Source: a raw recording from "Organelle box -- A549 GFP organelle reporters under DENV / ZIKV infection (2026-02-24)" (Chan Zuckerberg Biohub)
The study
Live A549 human lung adenocarcinoma cells, each well carrying one GFP-tagged organelle marker, were imaged in 3D every 6 hours on a spinning-disk confocal, in two uninfected wells, a dengue-virus well and a Zika-virus well. The collection lets organelle reporters and label-free phase be compared across these conditions.

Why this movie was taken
It is one uninfected control field, from well B1; 18 uninfected, 8 dengue and 9 Zika fields were filmed with this marker. Left panel: GFP-tagged MAP4, a microtubule marker, as a maximum projection that may not span the cells' whole depth, shown with gamma 0.7 and fixed contrast; the brightest parts can saturate. Right panel: label-free phase of the same field, one plane, reconstructed from brightfield. Scale 0.352 µm per pixel. Only 4 frames, at 0, 6, 12 and 18 h after the first frame; cells can move, divide or detach unseen between them. Bleaching, drift and focus were not corrected. The archive's virtual-stain nucleus and membrane channels are not shown. Fields of one well may overlap and are not independent replicates.

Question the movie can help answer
Without virus, how do the microtubule reporter, cell shape and cell number look over 18 h, as a baseline for the infected wells?

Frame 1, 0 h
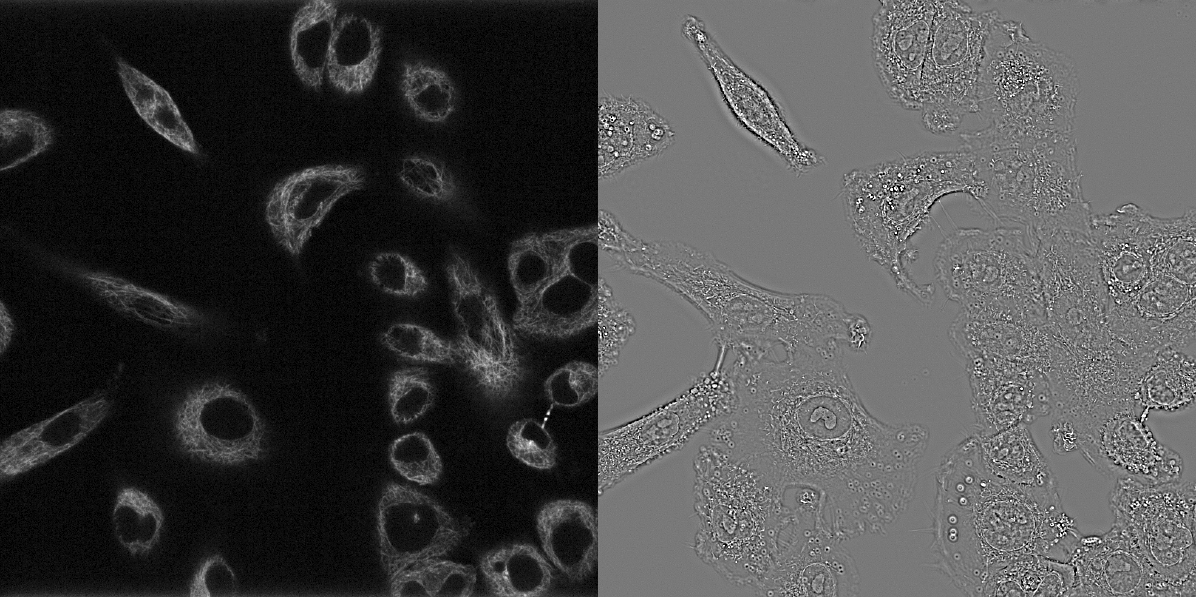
These A549 lung carcinoma cells are in ordinary growth, nearly all in interphase, with one pair finishing division. MAP4 binds along the microtubule lattice and, in other work, stabilises it against disassembly; microtubules serve as tracks for organelle transport, help maintain cell shape and are rebuilt into a spindle at mitosis. GFP-MAP4 therefore reports where microtubules lie, though its brightness also depends on how much reporter each cell makes.

Here MAP4 decorates fine, curving filaments that wrap around dark, reporter-free nuclei. The filaments run lengthwise in spindle-shaped cells and form baskets around the nuclei of rounder or well-spread ones. Several cells extend in phase well beyond their MAP4 signal, probably because the projection misses part of their depth, so a dark margin need not lack microtubules.

Toward the crowded side, two small cells remain joined by a thin bridge with intense MAP4 beads, the packed microtubules expected of late cytokinesis. A bright focus beside one daughter's nucleus is probably its centrosome. Elsewhere, cells form a loose epithelial patch with open substrate, and thin fibres across the crescent-shaped cell's concave edge suggest retraction.

With no virus present, later frames can show how far division, migration and crowding alone remodel this network.

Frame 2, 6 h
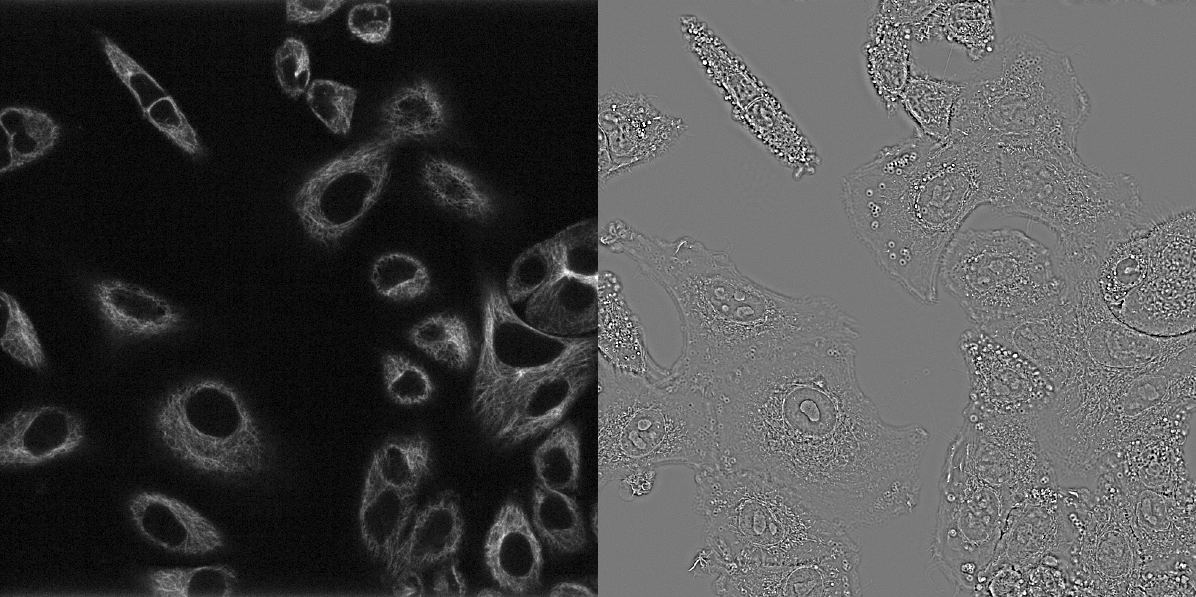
Over these 6 h the cells divide, spread and reshape while keeping dense interphase microtubules. The two large neighbours at the top of the patch have probably each divided between frames: four smaller, compact cells now occupy that area, one with a bright MAP4 wedge ending beside its nucleus, probably a bundle gathered near the centrosome. The beaded cytokinetic bridge is gone, consistent with abscission, although its daughters cannot be traced with certainty.

The isolated spindle-shaped cell was smooth in phase and is now covered in small blebs. A thin partition, marked by MAP4 and visible in phase, separates its two nuclei, so it has either divided into daughters pressed end to end or holds two abutting nuclei. The crescent-shaped cell has filled in much of its concave side and wraps MAP4 around a broad nucleus. The long cell nearer the open substrate has lost its MAP4-lined tail and spread, as expected when adhesion and polarity change.

On the crowded side, MAP4 brightens along a three-way junction between nuclei that was thinly marked at 0 h. Phase shows part of this group rounded into a thick dome, so crowding and added depth may explain the bright Y better than a centrosome does; a smaller focus between two nuclei below may be centrosomal. Such brightening can occur without virus.

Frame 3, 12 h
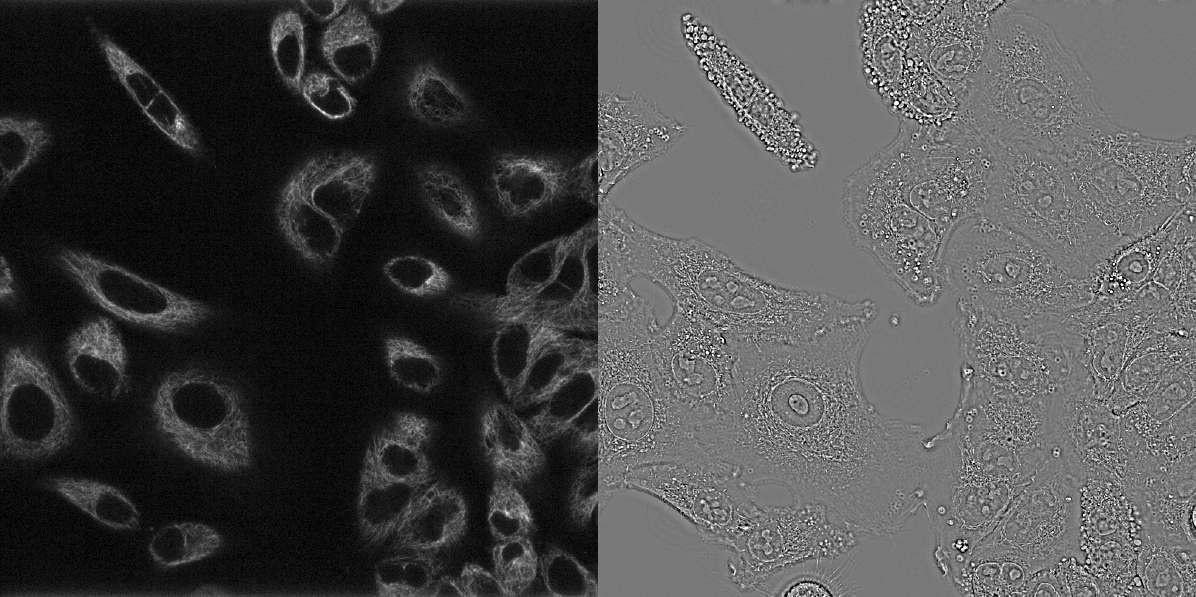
The uninfected cells keep dividing and joining into a sheet, and their microtubules are rearranged without being lost. Phase shows cells covering about 74% of the field, up from about 68%. The large cell facing the open substrate now touches the crowded patch, narrowing the gap between them to a small bay, with thin processes where they meet.

The former crescent-shaped cell had one broad nucleus and now two lie within the same outline, with a curved MAP4 bundle and a phase line between them, so it has probably divided unseen. On the crowded side, a compact, beaded pair with small nuclei and a bright MAP4 patch beside each also looks newly divided. At the lower edge, a rounded cell is held by radiating retraction fibres, the form that adherent cells take in mitosis [PMC9106588]; the visible part has only dim MAP4, and no spindle is resolved.

The bright Y-shaped MAP4 convergence has dimmed to thin lines, although phase still shows a three-way border there. The domed cells have probably flattened, as filaments now reach outward from their margin. The neighbouring focus is no longer evident. The long cell by the open substrate has lengthened again, with MAP4 along its axis, while the isolated spindle-shaped cell barely changes and keeps its partition.

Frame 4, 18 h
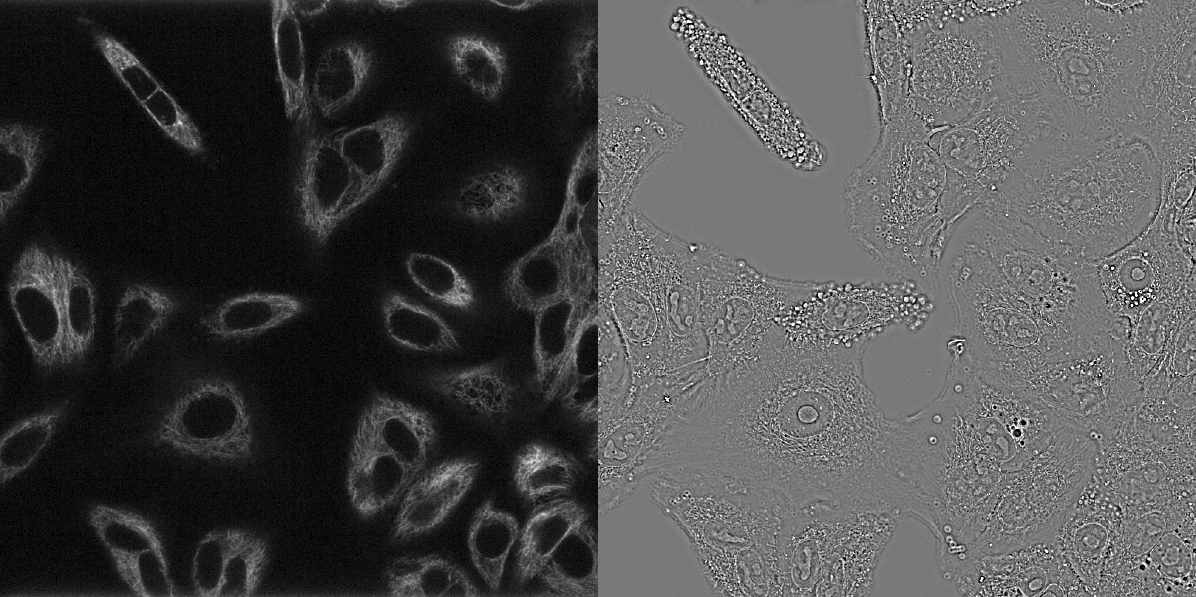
The uninfected cells are closing into a nearly continuous sheet, with their microtubules reoriented rather than lost. Phase shows cells covering about 81% of the field, and the bay between the two groups is now a small, nearly enclosed gap of roughly 740 µm². At its upper border, where the long cell's tip lay, a compact cell with a beaded surface carries MAP4 along its axis; it could be a daughter of that cell, since newly divided cells here look similar, or the same cell contracted. At the top of the patch, one compact cell has flattened and another has stretched along the open edge, but beaded cells remain at the field's border.

The two-nucleus unit in the upper patch persists, each nucleus now in its own MAP4 basket with a clear phase border between them, favouring two daughters over a binucleate cell. Near the lower edge, where the rounded cell is gone, two pairs of nuclei now lie side by side; mitosis of that cell is plausible but unproven.

On the crowded side, filaments run lengthwise between nuclei, while other cells show a fine mesh over theirs. The isolated spindle-shaped cell remains blebbed and partitioned. Two unspread daughters or one binucleate cell would both fit.

This control thus shows division, elongation and network reshaping without virus.

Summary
GFP-MAP4 marks microtubules, which help shape A549 cells, carry their organelles and are rebuilt into a spindle at mitosis. Across 18 h without virus, these cells divided, spread and moved toward a continuous sheet while keeping filamentous interphase arrays around their nuclei.

At 0 h they formed loose patches, and one pair was joined by a MAP4-beaded bridge typical of late cytokinesis. By 6 h the bridge was gone, two large upper cells had probably divided, and the crescent-shaped cell had filled in much of its concave side. The isolated spindle-shaped cell became blebbed and partitioned, then hardly changed. On the crowded side, a three-way MAP4 junction brightened as part of the group rounded into a dome. By 12 h the junction had dimmed, the crescent-shaped cell had probably divided, another compact pair had appeared, and a rounded cell with retraction fibres, probably mitotic, lay at the lower edge. By 18 h the gap between groups was nearly enclosed, and two pairs of nuclei lay near the lower edge. The divisions themselves fell between frames.

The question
This movie answers it partly. All four frames show filamentous, mostly perinuclear MAP4 without lasting collapse. Bright convergence at 6 h and elongated cells throughout show that neither is specific to infection. Cell shape is answered best: cells cover about 62, 68, 74 and 81% of the field in turn, and two other uninfected fields also fill in. Cell number rises, from roughly 28 nuclei to roughly 44 by eye, including those at the field edge, but cells crossing that edge and six-hour gaps prevent a division rate. Brightness within MAP4-positive areas of this field is nearly steady, yet it is not a firm baseline, because expression, depth, focus and bleaching all affect it and another control field varied more. One field cannot capture well-to-well variation or show what virus changes.

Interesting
1. The large, flat cell stays undivided in all frames, while its curved nucleolus becomes bean-shaped, oval by 12 h and round by 18 h. Nucleolar fusion fits, since in other human cells it takes hours and ends in rounding [PMC6879204]; reduced ribosomal RNA synthesis can also give a single round nucleolus [PMC10513380]. I am fairly sure of the shape change, less so of the cause, since phase is one plane. Test with 3D nucleolar imaging, EU labelling of new RNA, and DNA-content and senescence assays.

2. The isolated spindle-shaped cell is smooth at 0 h, then blebbed with a partition between two nuclei from 6 to 18 h, while cells in the patches flatten. It may have divided into daughters that failed to spread, or be binucleate, with poor adhesion or stress. The change and its persistence are clear, the cause uncertain. Test with DNA and membrane stains, focal-adhesion imaging and a viability dye.

3. The crowded-side MAP4 junction is thin at 0 h, bright at 6 h and dim again by 12 h, tracking the rounding and flattening of the cells around it. Thickness and packing are more likely than centrosome clustering. Confidence in the change is good, in the cause low. Test with pericentrin and membrane labels, filmed in 3D every few minutes.

